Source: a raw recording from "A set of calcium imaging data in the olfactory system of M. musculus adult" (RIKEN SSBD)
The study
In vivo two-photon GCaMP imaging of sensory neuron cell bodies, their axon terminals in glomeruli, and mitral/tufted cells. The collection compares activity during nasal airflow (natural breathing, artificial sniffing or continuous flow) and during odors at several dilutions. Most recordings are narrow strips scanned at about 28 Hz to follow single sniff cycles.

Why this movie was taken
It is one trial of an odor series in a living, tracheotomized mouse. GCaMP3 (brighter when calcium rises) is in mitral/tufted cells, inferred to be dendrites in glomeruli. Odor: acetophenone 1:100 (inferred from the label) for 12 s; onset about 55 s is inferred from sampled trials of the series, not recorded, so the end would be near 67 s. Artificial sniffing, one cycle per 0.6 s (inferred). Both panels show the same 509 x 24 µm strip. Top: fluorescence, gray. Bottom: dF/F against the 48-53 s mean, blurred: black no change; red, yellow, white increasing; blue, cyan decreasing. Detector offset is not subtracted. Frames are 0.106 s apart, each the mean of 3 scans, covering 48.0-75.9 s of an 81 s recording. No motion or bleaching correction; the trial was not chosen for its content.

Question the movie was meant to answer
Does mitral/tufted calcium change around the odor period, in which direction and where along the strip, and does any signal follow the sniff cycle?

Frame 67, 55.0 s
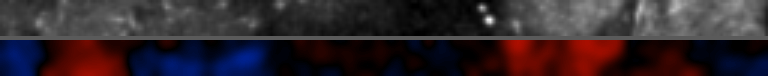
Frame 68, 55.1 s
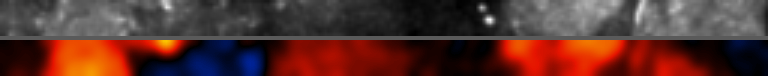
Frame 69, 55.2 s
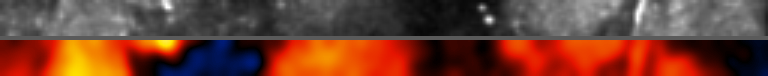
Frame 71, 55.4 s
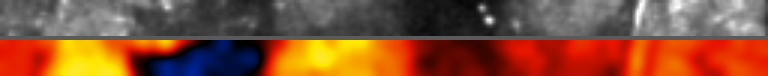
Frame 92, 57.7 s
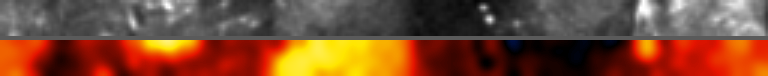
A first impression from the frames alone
An airflow-paced territory is briefly restrained by the odor, then builds up over several sniffs. Seen: the inner flank misses the airflow upswing due at about 55.3 s and stays below baseline while territories on both sides are strongly excited; it then pulses to rising crests, about +20% by 57.7 s and +45-50% by about 60 s. The missed upswing recurs in other trials according to the notes. The build-up coincides with the collapse of the far patch. Inference: the far patch may inhibit its neighbor through short-axon or periglomerular cells, and the neighbor may be released as the far patch falls silent. Facilitating or low-affinity input could produce the growth alone. The opposing time courses make interglomerular coupling a testable idea, not a demonstrated one.

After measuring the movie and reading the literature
Odor silences one sniff, then response grows
In one patch of the mouse smell center that pulses with airflow, the first sniff's pulse clearly vanished at odor onset in three of four trials (the fourth was within noise), and the response then grew over several sniffs in all four; what causes this is untested.

What causes these changes could not be tested: no axonal recording, blocker, other dilution or silenced neighbor was available. What is seen is firm for growth (4 of 4 trials) and good for the missing pulse (3 of 4).

Between the far patch and the third territory lies a patch about 90 um wide whose calcium rises and falls with each 0.6 s airflow cycle before odor. At odor onset its next crest, due at 55.33 s, is absent: 17 points below the fitted rhythm, whereas the lowest of 12 pre-odor crests was 8 below. A local measure agrees: crest minus preceding trough is -2, against 11 +/- 4.5 before. Neighbors on both sides are strongly excited in that sniff. By sniff 2 the pulse is back; over about eight sniffs the cycle mean climbs from -16% to about +65%.

In trials 13 and 15 the missed pulse lies below every pre-odor value on both measures; in trial 14 it points the same way but lies within noise. These trials are probably one field in one animal. A trial without measurable drift shows the sequence, so motion is not the cause; averaging three scans cannot delete a pulse. The short excerpt gives only 10-12 pre-odor crests.

The proposed mechanism, far-patch inhibition lifted as that patch falls silent, is neither shown nor excluded. The two traces oppose each other (r about -0.95), and the core always rises after the far patch falls. But other trials' far traces predict the core equally well, and in two trials over a quarter of the growth follows the far patch's decay. Far-patch fluorescence stays high in sniff 2, which seems to contradict inhibition; yet, corrected for slow indicator decay, its drive has already dropped to 62-74%. Pulses are nonetheless full size while most drive remains. An onset-triggered inhibition from any excited glomerulus, or from within the territory, fits the single-sniff form somewhat better; that is inference. Early suppression of the territory's own sensory axons is another open account.

The growth has a close precedent: Moran et al. 2021 (PMC8059884) found that raising concentration makes strongly responding glomeruli adapt while weak ones increase slowly in glutamate input, with matching calcium. So growth beside a fading neighbor can come from each glomerulus's own input. Related pharmacology (PMC8578712) shows that bulb circuits modify these slopes.

The likely source, Iwata et al. 2017, could not be read; its figure supplement may plot these trials. What may be new is small: one airflow-paced territory loses a single pulse as odor arrives. The decisive test is axonal calcium or glutamate there during that sniff, at several dilutions, with the far patch silenced.

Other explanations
A. Far patch inhibits its neighbor, and its decay releases it (first reader). For: cycle-mean correlation -0.93 to -0.96 in 4 of 4 trials; the core's half-rise follows the far patch's half-decay in 4 of 4 (1.99 vs 1.77, 2.61 vs 1.97, 2.23 vs 2.04, 2.68 vs 1.95 s); after the far patch is over 90% decayed the correlation is still -0.76, -0.75 and -0.49 in 3 of 4 (-0.04 in trial 11). Far-patch fluorescence is as high or higher in sniff 2, but calcium lags firing: with the decay time measured here (0.35-0.44 s), estimated far-patch drive is highest in sniff 1 and falls to 62-74% in sniff 2 (184 to 115, 235 to 174, 241 to 177, 202 to 138) and to about 34-49% in sniff 3. Release therefore could begin in sniff 2. Against: pulses are full size again while most of that drive remains; another trial's far trace predicts the core as well, so the correlation is not specific; a smooth rise unrelated to the far patch (sigmoid) fits better in 4 of 4 (R2 0.92-0.98 vs 0.88-0.93) but has one or two more free parameters; trials 13 and 14 have 26-29% of their rise still to come after the far patch is over 90% decayed; cycle-to-cycle changes show no consistent relation (0.20, -0.44, -0.28, 0.28). Across trials r = +0.54, n = 4: uninformative. About 0.25.
B. The odor suppresses the territory's own sensory axons at first (receptor antagonism or presynaptic inhibition), then weak activation accumulates. Equally consistent with the pixels; needs axonal imaging. About 0.15.
C. Odor concentration rises slowly in the nose. Immediate plateaus of left and third territories argue against slow delivery, but a low-affinity receptor is possible; it explains growth, not the dip. About 0.07 as sole cause.
D. Motion, bleed-through, detector undershoot, blood absorption. Far-patch fluorescence is equal or higher in sniff 2, when the dip is gone, so undershoot and scatter (which follow brightness) fail; blood changes within 0.1-0.3 s are too fast (established knowledge). About 0.03.

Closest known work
PMC8059884 (opened), Moran et al. 2021, is the nearest: glutamate onto mitral/tufted dendrites with facilitating, adapting, suppressive and biphasic courses over repeated inhalations; stronger odor adapts strongly responding glomeruli while weak ones build up slowly. Same: opposing time courses among glomeruli in one field. Differs and left as new: loss of a single airflow pulse at odor onset in a territory already paced by airflow, not described in the passages read.
PMC8578712 (opened): glutamate and calcium under artificial inhalation with pharmacology; blocking multisynaptic excitation reduces adaptation or enhances facilitation of the drive; calcium suppression persists after GABA-B block and is eliminated by APV+NBQX. No neighbor-to-neighbor test seen.
PMC3610170 (opened): mitral/tufted calcium by sniff number, habituating amplitudes; no suppression-then-growth case in the passages read.
PMC7378796 (opened): sniff locking of sensory and output neurons; cites Iwata 2017.
PMC6367436 (abstract opening only): strong lateral inhibition scarce, from a handful of unorganized surrounding glomeruli; weakens the presumption that the nearest bright neighbor is the inhibitor.
PMC11908152 (abstract opening only): model with interglomerular normalization.
PMC6597857 (abstract opening only): inhalation-linked timing across bulb cell types.

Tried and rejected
First measurement of trials 13-15 used unshifted regions mixing far-patch and flank pixels; registered (31, 30, 33 px) and repeated (then 16, 20). One script failed on a plotting name clash. A non-listed movie could not be opened. Phase shift as the cause: unlikely, phase before and during odor differs by at most 0.07 cycle in the three trials read (11, 13, 14; trial 15's output was cut off), and the first cycle falls below the pre-odor mean. Sniff delivery failure: rejected, neighbors respond in that sniff. My first argument, that far-patch inhibition is excluded because its fluorescence stays high in sniff 2, was withdrawn as too strong after deconvolution. Half-time correlation with the right territory (r -0.97, n = 4) treated as chance.

